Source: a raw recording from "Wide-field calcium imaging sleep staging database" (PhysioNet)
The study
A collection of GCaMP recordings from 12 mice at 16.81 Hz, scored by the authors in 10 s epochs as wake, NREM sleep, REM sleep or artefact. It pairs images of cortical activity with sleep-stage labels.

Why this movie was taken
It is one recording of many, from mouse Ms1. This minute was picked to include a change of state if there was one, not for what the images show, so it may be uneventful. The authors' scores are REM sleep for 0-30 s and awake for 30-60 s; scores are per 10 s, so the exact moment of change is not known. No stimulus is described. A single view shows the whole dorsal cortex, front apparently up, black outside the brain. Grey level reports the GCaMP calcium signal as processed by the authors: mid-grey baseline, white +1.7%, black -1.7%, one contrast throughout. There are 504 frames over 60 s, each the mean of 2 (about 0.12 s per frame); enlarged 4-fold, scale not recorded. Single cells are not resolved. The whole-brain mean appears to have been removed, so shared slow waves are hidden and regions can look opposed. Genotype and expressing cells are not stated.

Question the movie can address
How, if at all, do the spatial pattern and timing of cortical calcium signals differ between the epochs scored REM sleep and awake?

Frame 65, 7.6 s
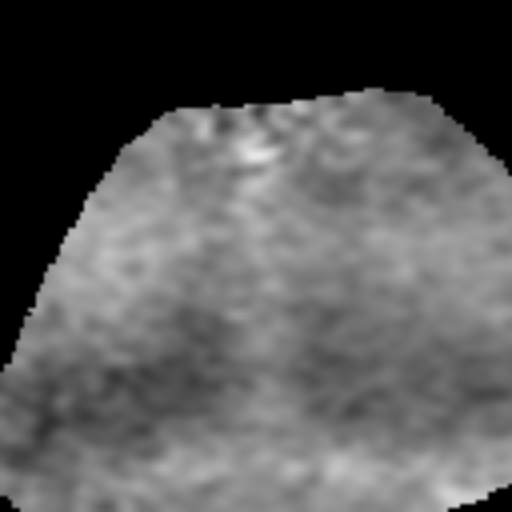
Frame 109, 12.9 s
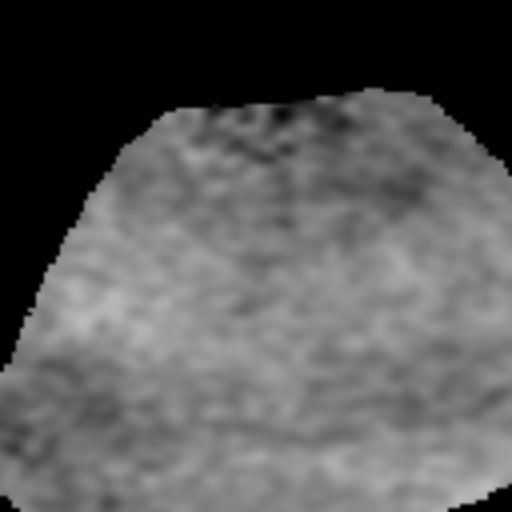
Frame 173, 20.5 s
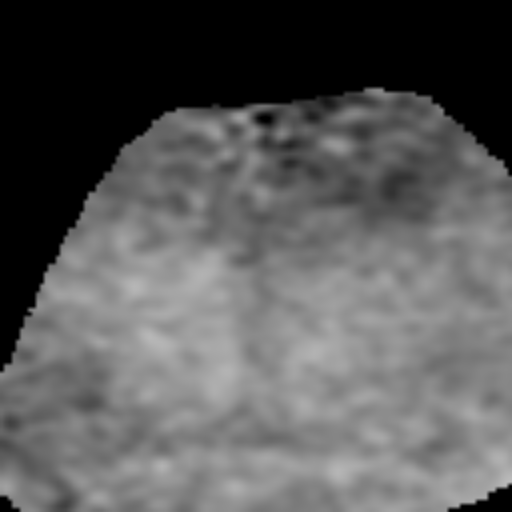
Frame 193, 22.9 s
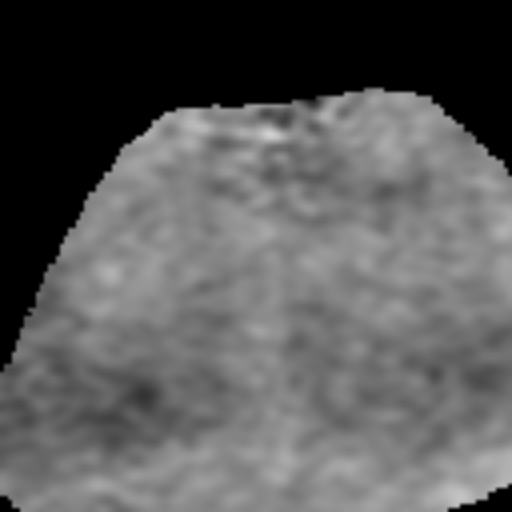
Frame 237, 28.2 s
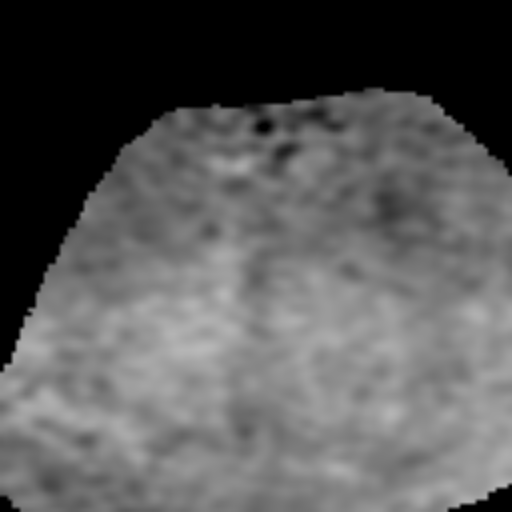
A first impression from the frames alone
A weak REM pattern at about 1.7-3.3 s looks like a miniature of the abrupt waking event, so front-low REM maps may be of two kinds. Seen: at 1.7 and 3.3 s frontal cortex is low on both sides while the anterior midline and posterior margin are bright. The same three-part layout returns far more strongly from 33.8 s. The front-low REM maps at 20.5 and 28.2 s lack the midline rise: the midline is flat or slightly dark, and sensorimotor-to-parietal cortex is raised instead. Inference: pooling all front-low frames as one REM map may mix two processes. One involves sinus-like sites and could be a twitch, a venous volume change or a small displacement. The other is confined to cortex and is a better candidate for regional firing. If so, the waking event may enlarge a mode already present in REM.

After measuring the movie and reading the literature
Early REM map adds midline signal to frontal dip
One of eight frontal-dip episodes in this mouse's REM sleep also had a bright front midline like the later waking event, but the midline and frontal parts can occur apart and the midline part may be blood-vessel signal, so this is weak evidence for a small version of waking.

What could not be tested comes first: there is no reflectance, EMG, anatomical image or signal before mean removal, so the cause of the pattern is open. The main template comparison also gives different answers with different template windows.

The pattern itself is there. At 1.3-5 s of scored REM sleep, frontal cortex is low on both sides while anterior midline and posterior margin are bright. The waking event from about 33.8 s moves the same sites the same way, about 2 to 5.5 times more strongly. Later front-low maps have a dark midline and raised sensorimotor-parietal cortex, and the maps differ beyond noise.

The early kind is rare. Of 8 front-low REM episodes in three movies of this mouse, 1 has a positive raw midline. Its beginning may be cut off by the excerpt. In a second mouse, Ms4, late REM joins a frontal dip to a bright midline, but its posterior rise is broad occipital cortex, so it is a partial repeat.

Is the early map a small waking event? Against 34-36 s it matches best over the whole field (0.77, 0.61, 0.36), and with midline and margin masked it loses that lead (0.71, 0.74, 0.73). An onset template, 33.7-34.3 s, favours the later maps in masked cortex (0.47 against 0.81). A 36-38 s template favours the early one (0.73 against 0.54). A cortical resemblance is therefore neither excluded nor established.

The midline separates from the frontal dip. At 6.5-9.5 s frontal cortex is at -0.09 while the midline is +0.32; an awake mouse shows midline swings with nearly flat frontal cortex. The posterior margin is less clear: its apparent persistence in contrast was inflated by a darkening reference band, and it also brightens in front-low REM with a dark midline. Fine texture was not a specific vessel marker.

My reading is an overlap of a front-low REM pattern with a separate midline signal, probably from blood, at about 0.55. Published vascular changes on waking from REM fit the waking event but do not show what happened at 1-5 s. The processing could have contributed: mean removal can create opposition between regions, the waking template is clipped in 1.1-1.35% of pixels, and the excerpt limits the count.

The caution against pooling front-low maps is fair. That waking enlarges a mode already present in REM is not shown. Nearest opened paper: PMC9653484, which already reports frontal motor suppression in REM and masks large veins.

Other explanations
1. One mode, weak in REM and enlarged on waking: about 0.2. For: whole-field r 0.77; masked r 0.73 with the 36-38 s template, above later REM maps. Against: midline and frontal parts occur apart; masked r falls to 0.47, below later maps, with the 33.7-34.3 s onset template; raw frontal-midline correlation in REM is -0.23, +0.45 and +0.67 in three Ms1 movies.
2. Whole-brain mean removal shaping or creating the opposite-signed sites: about 0.3 as a contributor, overlapping the others. For: signs are opposed and the mean cannot be recovered. Against as sole cause: 7 of 8 front-low REM episodes have a dark midline, and re-referencing to the median changes values by no more than 0.11, though this cannot undo the original removal.
3. Small displacement or twitch early: about 0.15. Against: slow over seconds, and frame-difference stays 0.16-0.17% at about 1-4 s against 0.18-0.20% at 34-36 s. That is a weak proxy and would miss slow shifts.
4. Two frontal neural patterns within REM, such as phasic and tonic: about 0.1. For: frontal maps differ reliably. Against: no behaviour channel, few episodes.
5. Noise: excluded for the maps' existence, not for generality.

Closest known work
Nearest: PMC9653484 (passages opened). Same: cortex-wide GCaMP in sleeping mice with global signal removed; motor cortex suppressed in REM, occipital and retrosplenial cortex raised; its leading REM pattern is stronger in phasic REM. Differs: large veins were masked, so midline signal was discarded; the passages read compare no REM map with an awakening map. Left as new: only that one REM episode in this movie adds a bright midline to a front-low map.
PMC7758068 (passages opened): blood volume rises in REM and reverses within seconds on waking. Differs: haemodynamic windows, no sinus/frontal map.
PMC9941497 (passages opened): pial arteries dilate in REM and constrict on awakening. Differs: single vessels by two-photon imaging.
PMC12119086 (search opening only): calls haemodynamic contamination well recognised in widefield calcium imaging.

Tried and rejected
Midline contrast against frontal flanks: correlates -0.73 to -0.88 with frontal level in REM, partly by construction; raw midline used instead. Posterior contrast: rise at 6.5-9 s was driven by its reference band, so it is dropped as evidence. Fine texture as a vessel marker: not specific. Two-template regression: weight 0.13-0.14 at 1.7-4.1 s against up to 0.49 at waking, but the template comes from the same movie. Masked template comparison: reverses with the 36-38 s template. Frame-difference: no early rise.

